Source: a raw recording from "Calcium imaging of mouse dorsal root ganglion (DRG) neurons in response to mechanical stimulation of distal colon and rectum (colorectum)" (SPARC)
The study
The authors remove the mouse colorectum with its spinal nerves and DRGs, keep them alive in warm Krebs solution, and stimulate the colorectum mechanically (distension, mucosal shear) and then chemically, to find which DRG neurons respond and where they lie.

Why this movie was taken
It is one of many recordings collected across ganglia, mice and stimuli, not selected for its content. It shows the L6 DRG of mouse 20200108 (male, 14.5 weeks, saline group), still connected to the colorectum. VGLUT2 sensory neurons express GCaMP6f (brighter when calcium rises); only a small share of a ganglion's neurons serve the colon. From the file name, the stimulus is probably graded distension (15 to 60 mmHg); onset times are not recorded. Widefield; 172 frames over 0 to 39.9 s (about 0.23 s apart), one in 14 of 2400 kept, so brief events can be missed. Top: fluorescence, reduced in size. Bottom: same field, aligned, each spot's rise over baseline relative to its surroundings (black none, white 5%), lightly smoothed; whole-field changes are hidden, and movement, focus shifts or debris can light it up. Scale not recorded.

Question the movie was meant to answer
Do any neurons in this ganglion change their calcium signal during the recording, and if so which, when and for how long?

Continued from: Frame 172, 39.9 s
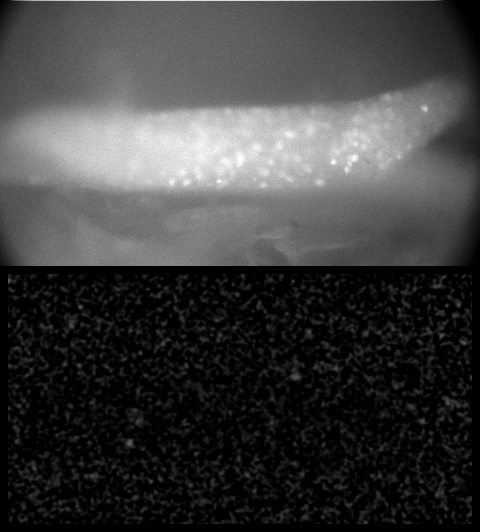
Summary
Colon afferents keep their somata in this ganglion; spikes from their endings can load the somata with calcium, which GCaMP6f reports. After a nearly quiet start, about a dozen soma-sized sources became active while most neurons, including the brightest, stayed flat. Four waves began near 1.6–2.1, 8.2, 14.5–14.9 and 21.2 s, each lasting about five seconds. Two other distension recordings from this ganglion also show four waves about six and a half seconds apart, and earlier work used four five-second steps of 15, 30, 45 and 60 mmHg (PMC6513768). The ganglion also shifted abruptly at 21.2 s and back at 26.1 s. Timed distension is therefore much likelier than rhythmic contraction. The touching pair and a cell beside the cluster took part in all four waves, the between cell only faintly in the first. The mid-ganglion neuron joined the second strongly, the third briefly and the fourth, then fired almost alone from 28.2 s and more weakly from 36.4–36.9 s, with no tissue shift. That later activity is probably spontaneous, locally driven or an after-effect of distension. Fixed positions favour calcium over movement.

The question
Yes, and the main responders and times are clear. About twelve compact sources change, most repeatedly, plus one diffuse patch. The 8.4 s frame shows the pair, the between, tip, cluster and mid-ganglion cells, and the hazy-side source. Responses lasted from about one second to over five; the mid-ganglion cell stayed raised from 28.2 to about 36 s. The 18.9 and 26.1 s frames show changing membership, and 39.9 s near-rest. The exact count is uncertain because the hazy-side source may be several defocused cells and neighbours overlap. If the waves are the four pressures in rising order, the pair and the cluster cell behave like low-threshold afferents and the mid-ganglion cell like one recruited at the second step, but its later solitary firing makes that class unsafe. Stimulus times are not recorded, so colon origin and threshold cannot be proven. The map's ceiling, frame sampling and hidden whole-field changes also limit amplitudes and brief events.

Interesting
1. The hazy-side neuron near the lower margin fires in brief pulses at wave ends, in mid-wave and long after the waves, peaking for example at 20.5, 24.5, 26.4, 35.2, 37.1 and 39.4 s. The speck at 0.0 s matches its position. The same site also pulses in a shear recording from this ganglion, so it probably fires spontaneously or serves another target rather than sensing relaxation. Moderate confidence. Test: record without any stimulus, and align the full recording with colon pressure.

2. The mid-ganglion neuron responds strongly when the usual responders are silent, from 28.2 s. Moderate confidence that its drive then differs from the distension steps; low on what it is. Contraction is less likely if the bath held nifedipine, as in the earlier preparation (PMC6513768). Test: probe the colon locally, film its wall, and compare with and without smooth muscle block.

3. The tip signal of the first wave sits beside, not on, the tip cell of later waves, and passes over to it at 8.4 s while the pair's upper member holds still. The cluster cell and the pair's lower member show the same pattern: one side rises first and fades, the other lasts. Adjacent early-fading and lasting neurons would explain all three. The later tip cell, at one position, still varied in duration from the second wave to the fourth. Moderate confidence in two tip neighbours, lower for the others. Test: confocal or two-photon imaging during repeated, measured distensions.

